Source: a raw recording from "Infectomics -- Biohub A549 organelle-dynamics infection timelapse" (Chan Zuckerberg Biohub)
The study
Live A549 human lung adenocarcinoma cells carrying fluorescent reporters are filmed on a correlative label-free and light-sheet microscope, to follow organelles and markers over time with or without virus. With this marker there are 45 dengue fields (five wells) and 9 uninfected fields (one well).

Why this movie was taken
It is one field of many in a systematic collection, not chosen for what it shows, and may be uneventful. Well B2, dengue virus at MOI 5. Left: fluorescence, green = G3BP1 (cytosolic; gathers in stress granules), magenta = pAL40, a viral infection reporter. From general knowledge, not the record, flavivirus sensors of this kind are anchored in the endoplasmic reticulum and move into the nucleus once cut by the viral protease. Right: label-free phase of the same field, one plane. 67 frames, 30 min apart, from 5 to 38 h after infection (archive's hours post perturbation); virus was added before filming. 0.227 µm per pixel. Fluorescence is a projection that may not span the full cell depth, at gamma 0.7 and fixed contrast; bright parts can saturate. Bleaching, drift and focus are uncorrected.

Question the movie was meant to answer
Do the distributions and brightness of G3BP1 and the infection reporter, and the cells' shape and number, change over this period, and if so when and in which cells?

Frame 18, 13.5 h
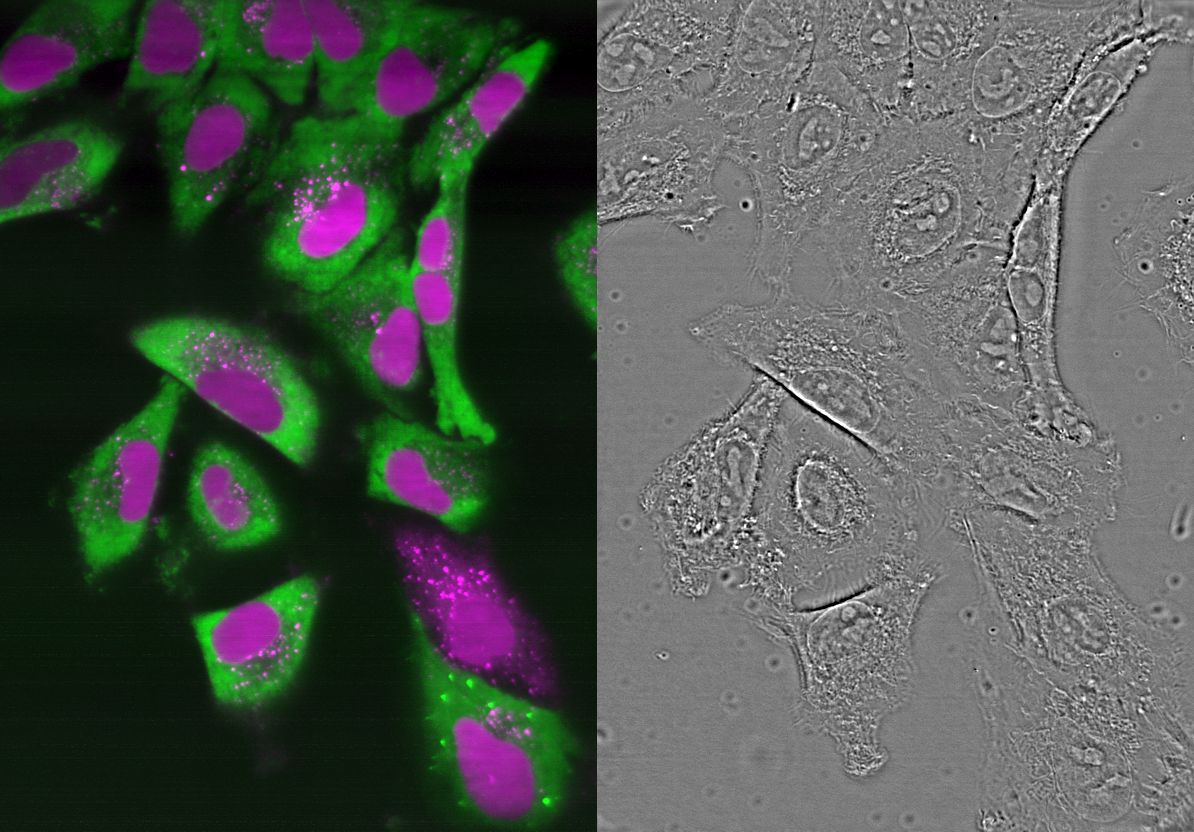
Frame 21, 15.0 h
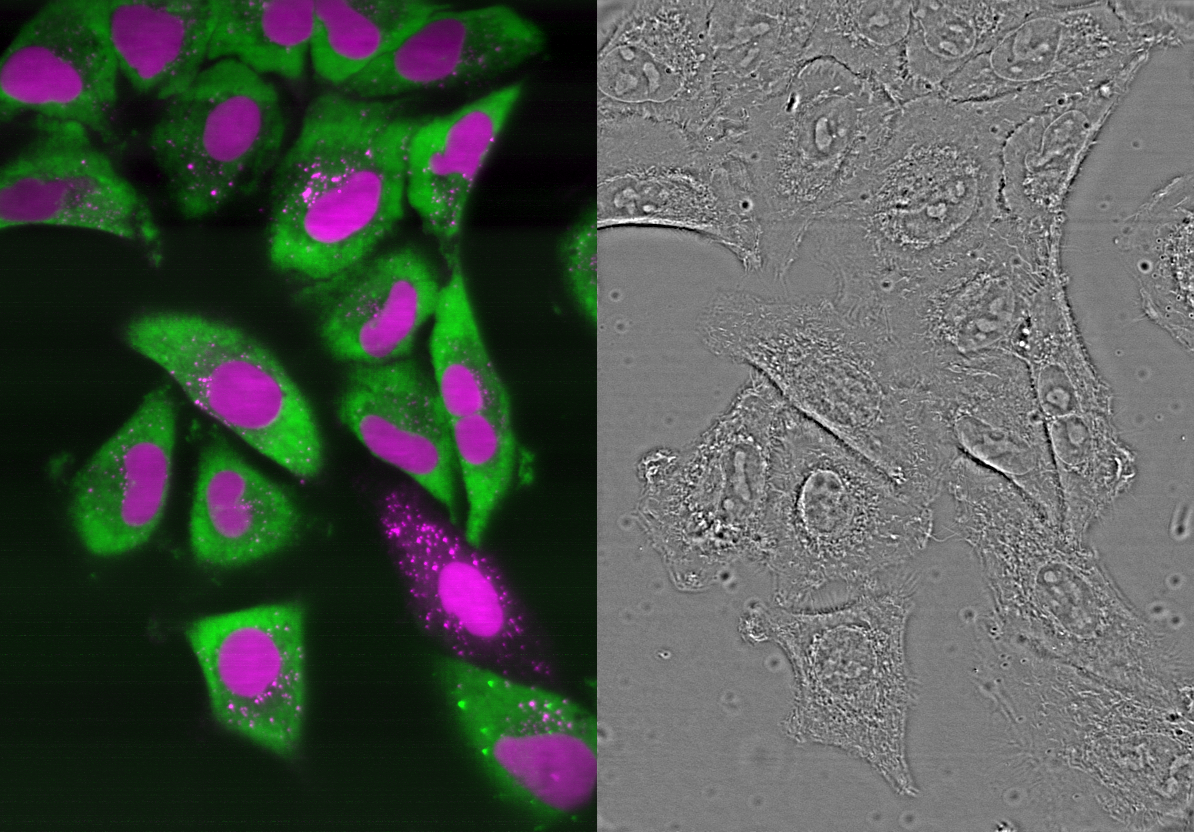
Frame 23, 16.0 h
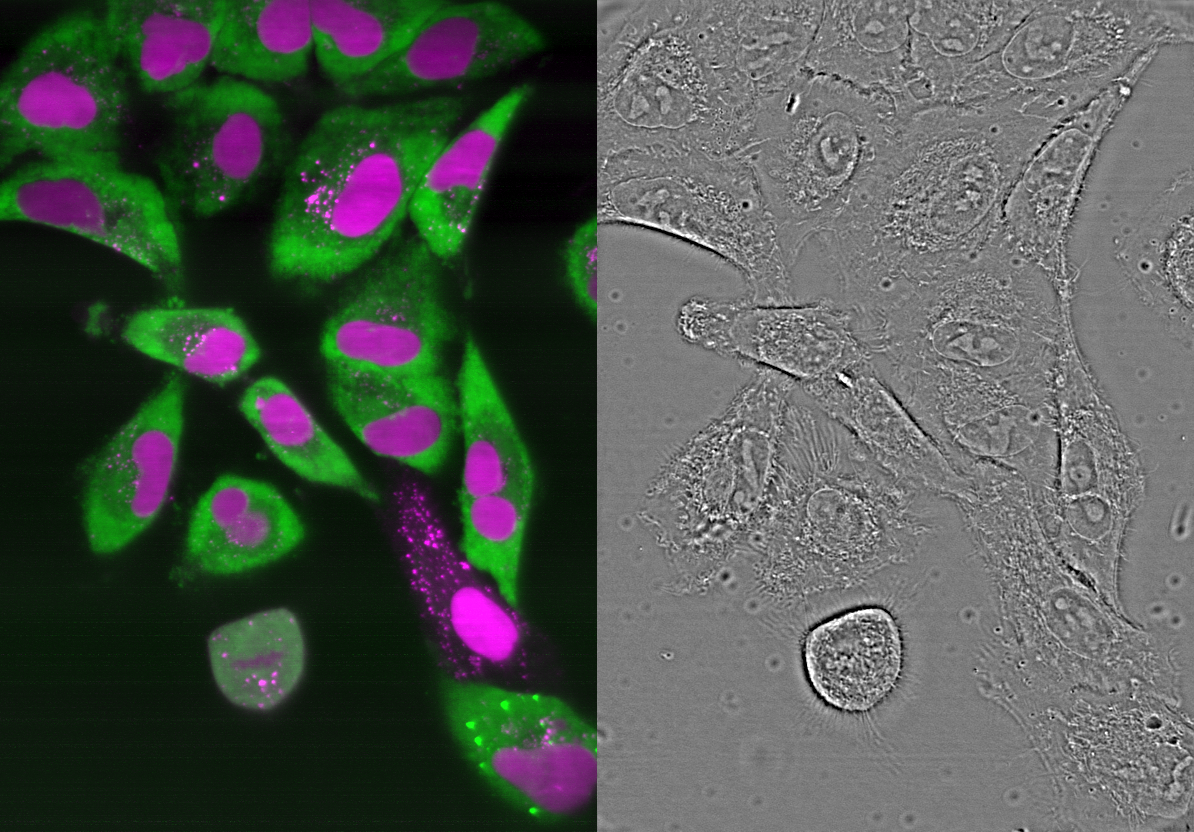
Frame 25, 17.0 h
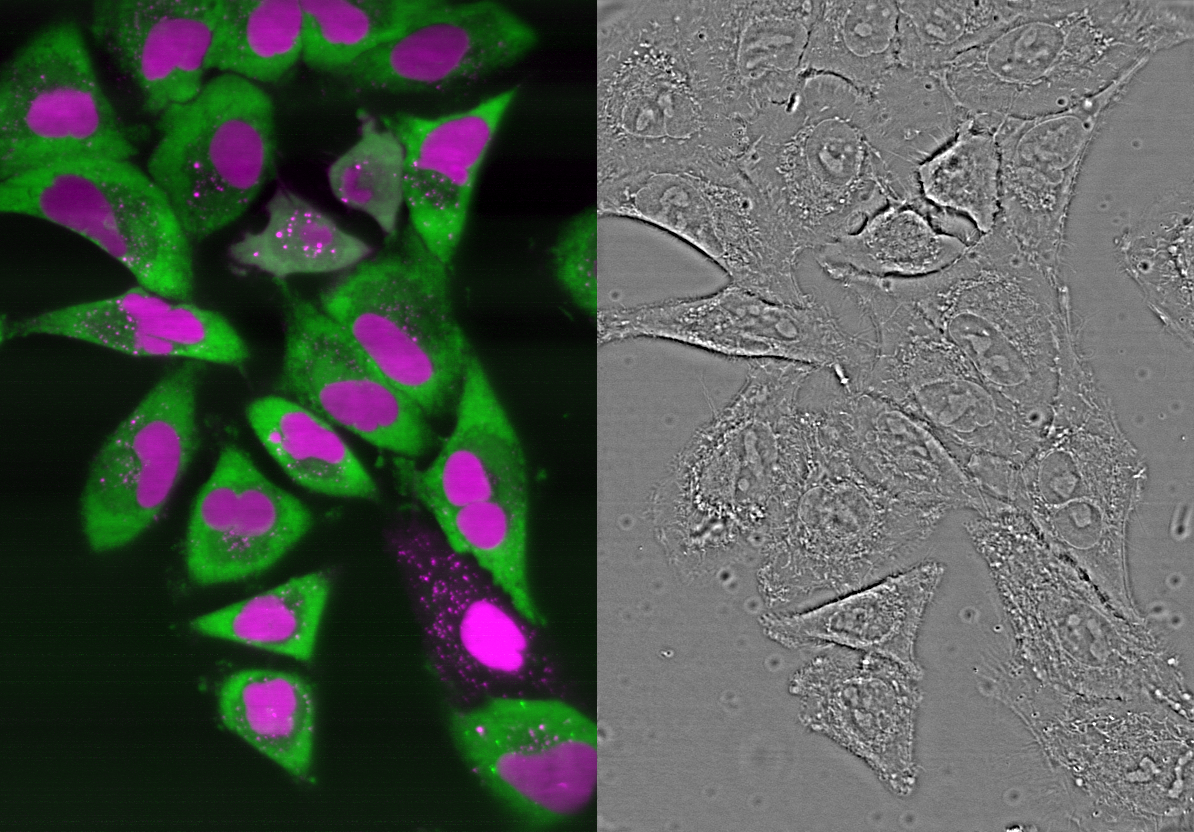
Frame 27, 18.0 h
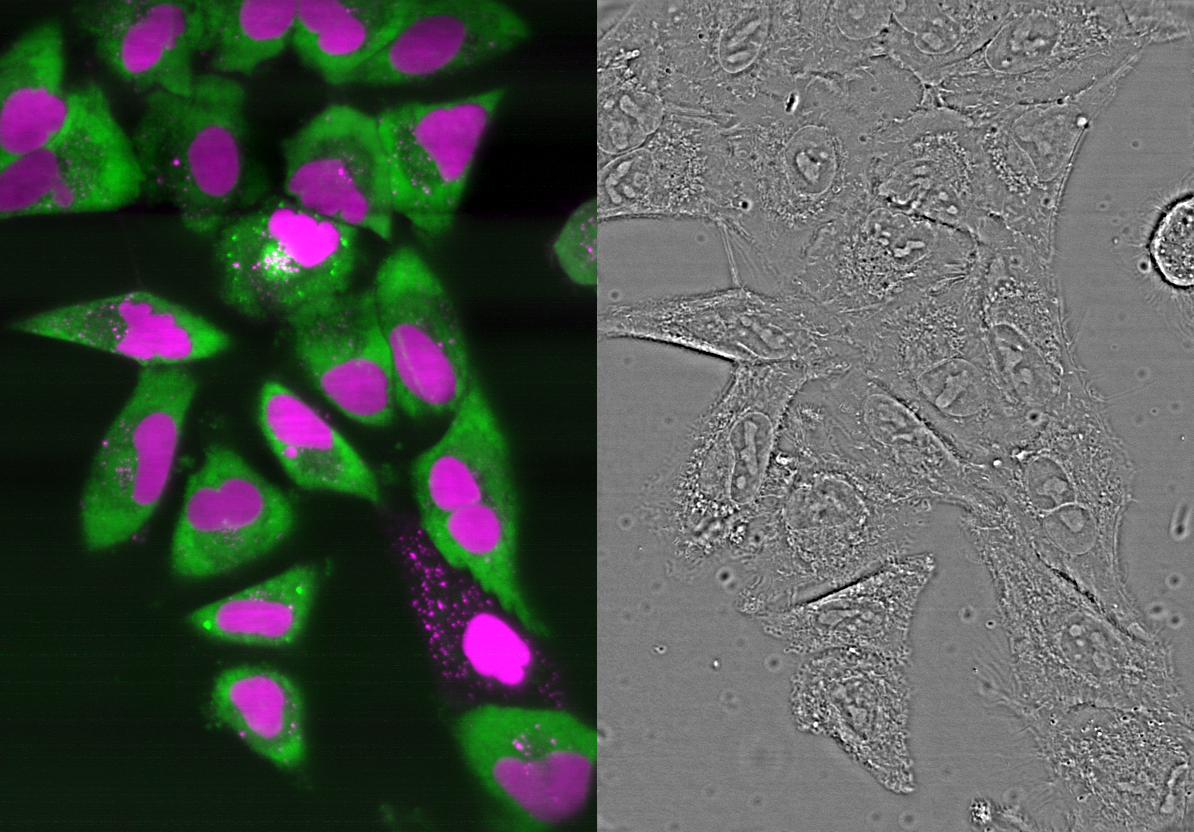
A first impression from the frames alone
G3BP1 foci form, dissolve and re-form out of step between neighbours under dengue. Seen: the long lower cell holds foci from 13 to 17 h and clears by 18 h. The spindle-shaped cell fills with foci by 24.5 h and is almost smooth at 25.0 h, while a touching cell keeps its own foci. Known: stress granules dissolve within tens of minutes once translation resumes, and dengue is generally reported to suppress them. Inference: each cell runs its own stress cycle, and suppression in this lung line is leaky or intermittent. Nuclear pAL40 level does not predict which cell responds.

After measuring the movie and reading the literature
Dengue-infected lung cells make and unmake stress-protein spots
In four dengue-infected wells of lung cells, small spots of the protein G3BP1 that look like stress granules build up in some cells and later vanish; three cells checked by eye formed them twice, and two uninfected fields showed almost none.

What could not be tested comes first. G3BP1 alone cannot tell stress granules from other G3BP1 bodies, and nothing here reports translation, eIF2alpha or PKR. Identity and cause are inferred.

G3BP1 is spread through the cytoplasm of resting A549 cells and condenses into stress granules when translation initiation stalls. In this dengue well bright foci come and go inside single cells. The clearest case is the long lower cell: smooth at 12.5 h, five to ten foci from 13 to 16.5 h, none at 18 h, ten again by 19.5 h, none at 21 h. The spindle cell fills at 23.5-24.5 h and is clear by 25.5 h while the binucleate cell beside it keeps its foci.

In four dengue fields, 29 of 73 track segments switched on, 11 switched off and 3 switched on again; segments are not unique cells. By eye, 3 cells had two bouts: this lower cell, one in A2 and one in B1. Clusters of foci filled 45-54 of 67 frames in dengue fields and 1 and 0 in two uninfected fields, which share one well.

Several measurements cut against a simple cycle. Most responding segments, 18 of 29, never switched off while tracked. The stage jumps at frames 40-43 in several wells, and the spindle, A2 and B1 cells and 3 of 11 automatic clearings fall close to it, so handling may have helped to clear them. The binucleate cell was not cleared, and the lower cell's two clearings lie well before it. Two neighbours switched on in the same frame, 18.5 h. Changes in foci were uncorrelated within fields and nuclear pAL40 did not predict foci, but both tests are small and give no proof of independence.

Could the projection make this? It may not span the cell, so foci could drift out of it; but whole sets vanish while nuclei stay sharp, in some cells and not their neighbours. Display scaling is fixed, and no averaging over time was described.

The best reading is an infection-linked stress response run cell by cell, with timing that fits PKR-dependent eIF2alpha phosphorylation in DENV4-infected A549. The main rival is RNase L-induced bodies, common in A549.

The record has no paper. Oscillating stress granules are known for hepatitis C, Newcastle disease and Sendai viruses. The nearest opened paper, Roth et al., recalls few sporadically oscillating granules in dengue-infected Huh7; the original could not be opened. What remains new is their presence in many tracked A549 cells and repeat bouts in three: a new case of a known behaviour.

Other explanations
1. RNase L-induced bodies, alone or mixed with stress granules (about 25%). For: A549 activates RNase L early and RLBs occur in dengue infection (PMC11234502); many foci are small, round and persistent. Against: clearing and regrowth in the lower cell; but RLB reversibility was not established here.
2. Handling at about 25 h (frames 40-43) cleared foci (about 7% for the phenomenon as a whole, much higher for particular clearings). For: stage jumps in B2, A2, A3, B1; the spindle, A2 and B1 cells and 3 of 11 automatic offs clear within about 2 h of them. Against: the binucleate cell keeps its foci through it; the A2 cell was already fading at frames 39-40 before its jump; the lower cell clears twice at other times, and about 7 offs lie elsewhere.
3. Focus or projection depth (about 3%). For: the projection may not span the cell, so foci could leave it. Against: all foci of a cell go while its nucleus and cytoplasm stay sharp and phase sharpness is steady.
4. Reporter overexpression, phototoxicity or ageing (about 3%). Against: same imaging gives almost none in uninfected cells, though from one well.
5. Other G3BP1 assemblies, such as the perinuclear bright patches (about 2%).

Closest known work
Nearest opened: PMC5225315 Roth 2017. It recalls that DENV induced 'few sporadically oscillating SGs' in Huh7 in the group's earlier work, reports no eIF3B SGs in DENV-infected Huh7, and translation repression in A549 too. Same: dengue, oscillating SGs. Left as new: the foci seen in A549, in many cells, with repeat bouts in 3 cells.
Ruggieri 2012 (PMC3873964): not in the open collection; known only through papers citing it.
PMC7552005 Eiermann 2020 (opened): PKR/GADD34 oscillating SGs in HCV, NDV, SeV; dengue oscillation not found in passages read.
PMC10653888 (opened): PKR-dependent p-eIF2alpha in DENV4-infected A549, peak 24 h; no granule data in passages read.
PMC11234502 (opened): flaviviruses do not inhibit G3BP1 and PKR activation leads to SGs, yet A549 often make RLBs; names the main rival.
PMC11962251 (opened): delayed SG formation by DENV; HCV oscillation.
PMC10830107, PMC6613768: abstracts only.

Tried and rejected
- First spot counter returned nothing; replaced by a local-contrast detector checked by overlay. It finds obvious foci, misses some, and has a background of about 10-20 per uninfected field.
- Corrected on re-check: my first version said the A2 and B1 cycles lay away from the stage jumps. They do not; their clearings fall near frames 40-44.
- Plate-wide trigger for onset: not supported, field onsets differ. A shared effect on clearing at about 25 h is not excluded.
- Cell motion in B2 falls at frame 28, when two cells switch on; A2, A3, B1 do not share it, one uninfected field also dips then. A local trigger is not excluded.
- Automatic tracks assign foci to the nearest nucleus, so some bouts are cross-assigned and others missed.
- Uninfected fields got the cluster count, not per-cell tracks, because their nuclei lack the reporter.

